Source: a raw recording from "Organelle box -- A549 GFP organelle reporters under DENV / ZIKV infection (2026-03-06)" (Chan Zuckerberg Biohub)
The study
Live A549 human lung adenocarcinoma cells, each well carrying one GFP-tagged organelle marker (MAP4, TOMM70, VPS35, ATG101, ATP1B3 or PEX3), were imaged in 3D every 6 hours on a spinning-disk confocal in two uninfected wells, a dengue-infected well and a Zika-infected well.

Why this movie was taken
It is one of 9 MAP4 fields from the dengue well (C1); the collection also has 8 Zika and 18 uninfected fields with this marker. Nobody chose it for what it shows, and it may be uneventful. Left panel: GFP-MAP4, a marker for microtubules, as a maximum projection that may not span the whole cell depth, reduced in size, gamma 0.7, fixed contrast; the brightest parts can saturate. Right panel: label-free phase of the same field, one plane, reconstructed from brightfield. There are 4 frames, at 0, 6, 12 and 18 h after the first; filming began a few hours after virus was added, dose not given. Scale 0.353 µm per pixel. No channel reports which cells are infected. Cells can move, divide or detach unseen between frames. Bleaching, drift and focus are not corrected. Fields of one well may overlap and are not independent replicates.
Question the movie can be used to ask: do the microtubule marker, cell shape or cell number change over 18 h in the dengue well, and does any change differ from that in uninfected wells?

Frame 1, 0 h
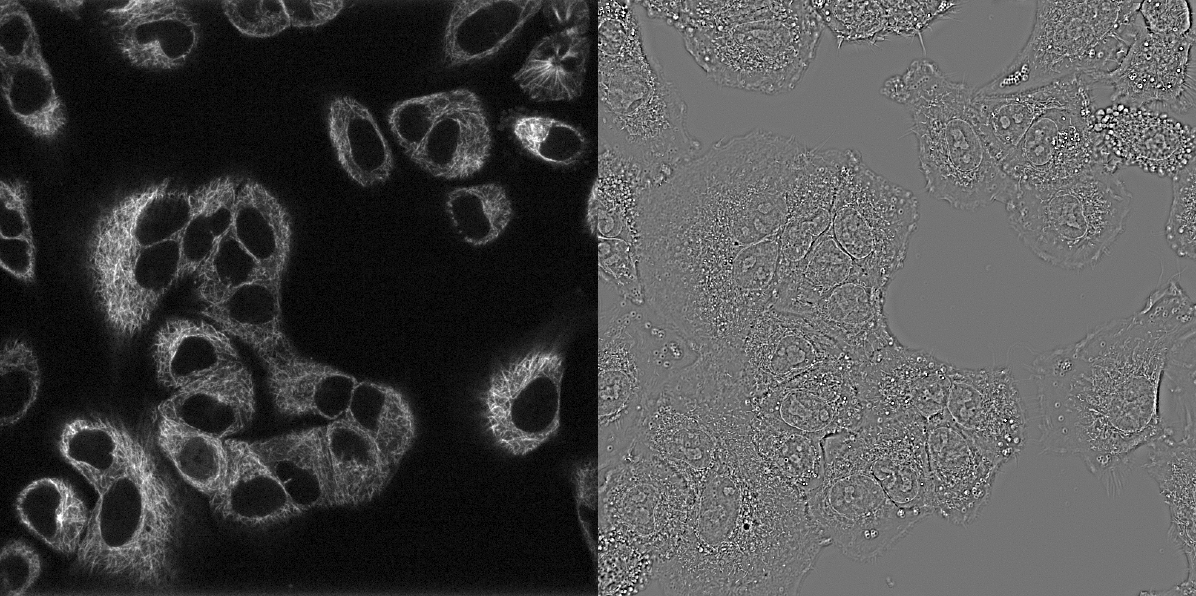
These A549 lung epithelial cells each hold a microtubule network that shapes the cytoplasm, positions organelles and serves as track for dynein and kinesin cargo. MAP4 binds along the microtubule lattice and stabilises it, so GFP-MAP4 reports microtubule arrangement but also how much MAP4 is bound. From other work, dengue virus enters by endocytosis, replicates on remodelled ER membranes near the nucleus and takes about a day or more to complete a cycle. The experiment asks whether that programme alters microtubules, cell shape or survival.

At this first time point most cells look like healthy interphase epithelium. Fine, curving filaments fill the cytoplasm and wrap around nuclei that largely exclude MAP4, and the cells sit in cohesive islands with open substrate around them. In phase, broad, thin lamellae spread beyond the MAP4 signal, so the peripheral microtubules there probably lie outside the projected depth.

Cells already differ. One at the upper right edge has thick fibres radiating from a centre, perhaps an aster or a converging array sectioned away from the nucleus. Nearby, a compact, granule-packed cell has intense MAP4 beside its nucleus, possibly from stress or rounding. Neither identifies infection, and this early most differences are probably pre-existing.

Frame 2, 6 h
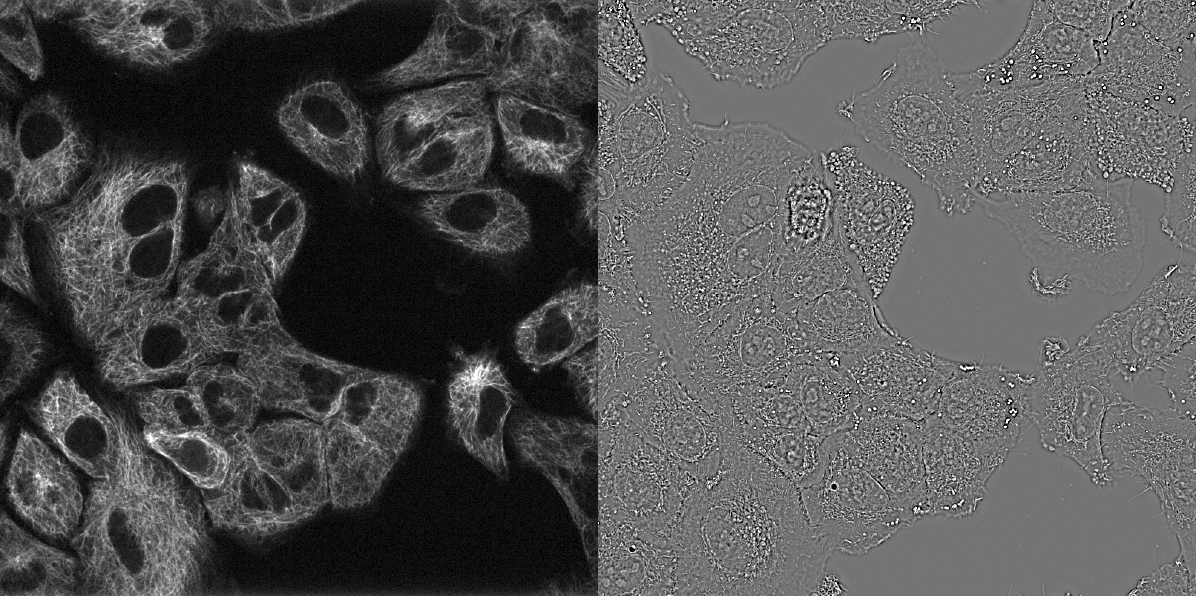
The cells keep a dense, intact microtubule network, with no field-wide collapse or bundling. MAP4 filaments now reach farther toward cell margins and cross several nuclei, while phase outlines of the main island change little. MAP4 fills about four fifths of the area the cells cover in phase, up from under three fifths at 0 h. Uninfected fields make a similar jump over the same interval, so the projected depth has probably shifted relative to the cells and this need not mean microtubule growth or a viral effect.

Individual cells do remodel. Beside the persistent binucleate cell, one cell has become compact and strongly textured in phase with only faint MAP4; mitotic rounding or death could explain it. Its neighbour, smooth at 0 h, has partly separated and become packed with granules, and MAP4 strands now run between what look like two nuclear profiles. The earlier granule-packed cell near the right edge is still granular but flatter, with a filamentous network, arguing against irreversible rounding if it is the same cell. Across the gap, a narrow cell with intense MAP4 may be the formerly broad cell retracted, or a daughter. None of these changes identifies dengue infection; granule-packed cells also occur in uninfected wells.

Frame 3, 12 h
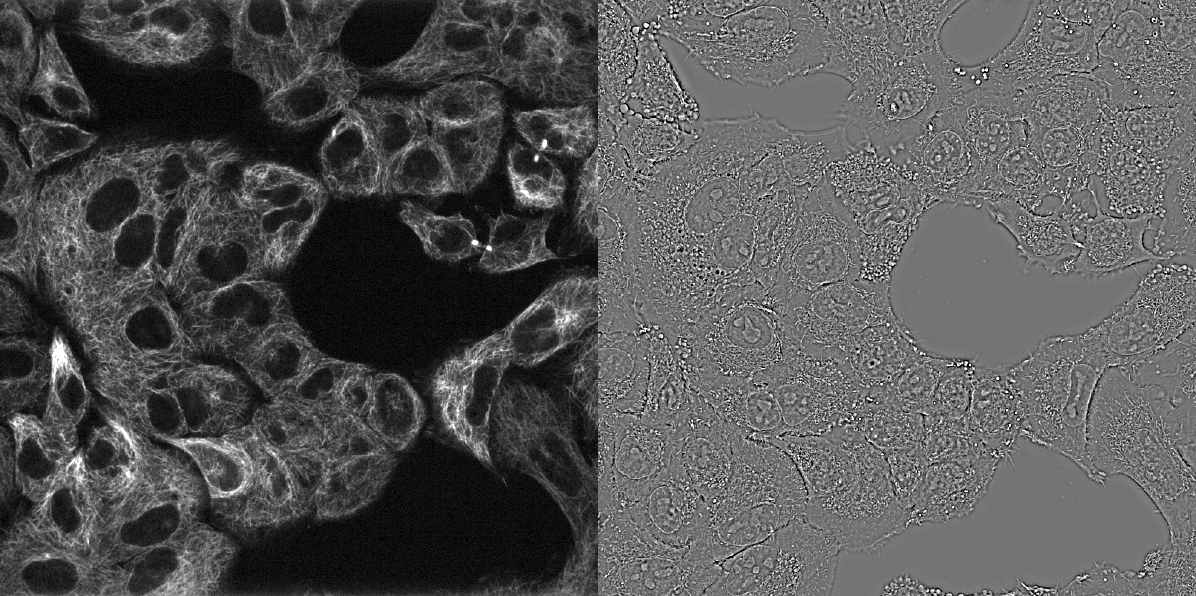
The population is still proliferating: two cell pairs at the upper right are finishing cytokinesis. Each pair is joined by a bridge with two intense MAP4 spots, 5-6 µm apart, flanking a darker gap, as expected of microtubule bundles on either side of a midbody. Both pairs already have interphase-like arrays around re-formed nuclei, so mitosis itself fell between frames. The parents were probably the single interphase cells there at 6 h, one of them the granule-packed cell, so its granularity did not mark a dying cell.

Beside the binucleate cell, the compact cell is gone and two nuclei surrounded by filaments occupy its place. This favours mitotic rounding followed by division over death, although neighbours could have moved in. The granular cell has rejoined the island; phase now outlines two nuclei in it, with MAP4 strands between them, so it is probably binucleate or a closely apposed daughter pair. The large binucleate cell has gained a few small, dark, round compartments beside its nuclei, matched by pinhole gaps in MAP4, perhaps early vacuoles.

Cells have spread and migrated to narrow the gaps. At the lower left, a tapered cell concentrates MAP4 at its tip, probably from bundling in a narrow, thick process. Networks elsewhere remain intact, with no evident dengue-type damage, but infection status is unknown.

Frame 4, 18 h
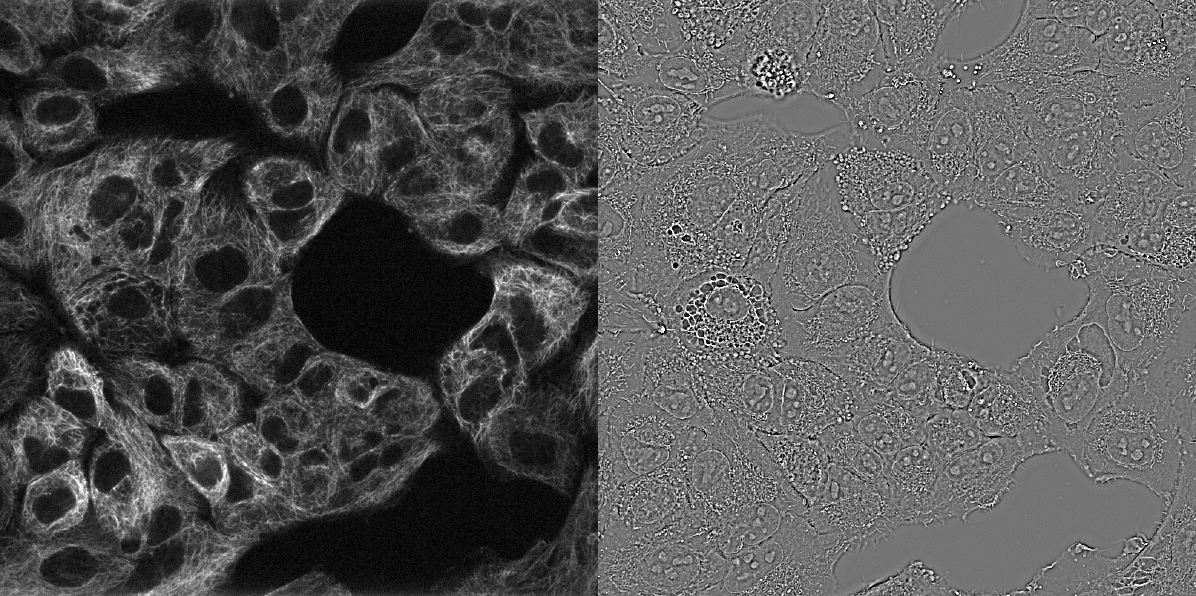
One cell in the main island has become strongly vacuolated. Phase shows many round compartments, the larger ones 3-4 µm across, packed around its intact nucleus, where cytoplasm was only finely granular at 12 h; MAP4 filaments now curve around voids. The binucleate cell next to it has fewer vacuoles, larger than at 12 h, each leaving a gap in MAP4. Swollen ER or endolysosomes could displace microtubules this way. Zika virus induces massive ER-derived vacuoles (PMC6971992), but general stress would fit too, and most neighbours keep dense networks.

In the upper gap, a rounded, heavily granular body has appeared with little MAP4 signal, probably a dying cell or one above the projected depth. Across the central gap, a cell surrounds or abuts a large MAP4-free crescent beside its nucleus, perhaps a giant vacuole, retracted cytoplasm or a cell-in-cell structure. The granular cell clearly holds two nuclei, and the tapered cell has broadened, its dense MAP4 tip gone, so that bundling was transient.

Both cytokinetic pairs have lost their midbody-flanking spots and spread into the sheet, so abscission is likely. Proliferation and spreading thus dominate, with localised damage late. Three uninfected fields show no comparable honeycomb cell at this time and another dengue-well field does, which makes infection a plausible cause but not a shown one.

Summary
A549 cells use microtubules to organise the cytoplasm, carry cargo and build the spindle and the intercellular bridge. GFP-MAP4 reports this lattice and the MAP4 bound to it. At 0 h cohesive islands held filament networks wrapped around nuclei. By 6 h filaments appeared to reach farther outward and over nuclei, probably because the projection captured a different depth of the cells, and a compact, textured cell appeared beside a binucleate cell. By 12 h two filament-surrounded nuclei lay near its place, favouring division without proving it. Two other pairs were in late cytokinesis, with intense MAP4 flanking each midbody; by 18 h those spots were gone, so abscission was likely. Meanwhile cells spread and migrated, narrowing the gaps. At 18 h one island cell was heavily vacuolated, with filaments curving around voids; its binucleate neighbour, which had small dark compartments at 12 h, held fewer but enlarged vacuoles. A rounded granular body, possibly a dying cell, had appeared in the upper gap. Most cells kept intact networks, so growth dominated and visible damage stayed localised.

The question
The movie answers partly. Visible nuclei rise from about 36 to about 60 by a hand count, and cell cover from roughly 74 to 89% of the field, between 0 and 18 h. The 12 h bridges show that division contributes, although cells entering the field also could. Cell shape changes through spreading and, late, through vacuolation of two adjacent cells. The MAP4 network shows no general collapse or bundling, nor the perinuclear cages reported for flavivirus-infected cells (PMC10766649). Three uninfected fields also gained cover, divided, and showed a similar 0 to 6 h extension of MAP4, so none of these points to dengue. A Zika-well field at 18 h did contain cells with MAP4 pulled into rims around clear spaces, so widespread damage of that kind would have been recognisable here. Honeycomb vacuolation is the candidate difference: it appeared at 18 h here and in a second field of the dengue well, but in none of those three uninfected fields. With so few cells, one infected well and no infection marker, this is suggestive only. Early or sparse infection could leave most cells unchanged.

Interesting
1. The cell that vacuolated between 12 and 18 h kept a recognisable nucleus and deformed microtubules, and the adjacent binucleate cell vacuolated more mildly from 12 h. Swollen ER, macropinosomes or endolysosomes could do this, from infection or stress. I am confident of vacuolation, not of cause. Dengue NS3 or dsRNA staining with ER and LAMP1 markers, plus vacuole counts in all dengue and uninfected fields, would test it.

2. The granular cell showed one nucleus at 0 h, a nuclear region divided by MAP4 strands at 6 h, and two outlined nuclei at 12 and 18 h. A division with failed cytokinesis, or two tightly apposed daughters, would fit better than one lobed nucleus, though lobing at 6 h is possible. Confidence is moderate, since no mitosis was caught. DNA, lamin and membrane labelling, imaged every few minutes, would separate these.

3. Across the central gap, a cell at 18 h has a curved boundary around its nuclear region beside a MAP4-free crescent. This could be cell-in-cell engulfment, a giant vacuole, retracted cytoplasm or overlapping neighbours; the Zika-well field has several cells with similar clear spaces at 18 h. Confidence is low. Membrane labelling of mixed, differently marked cells, imaged every few minutes, would distinguish them.

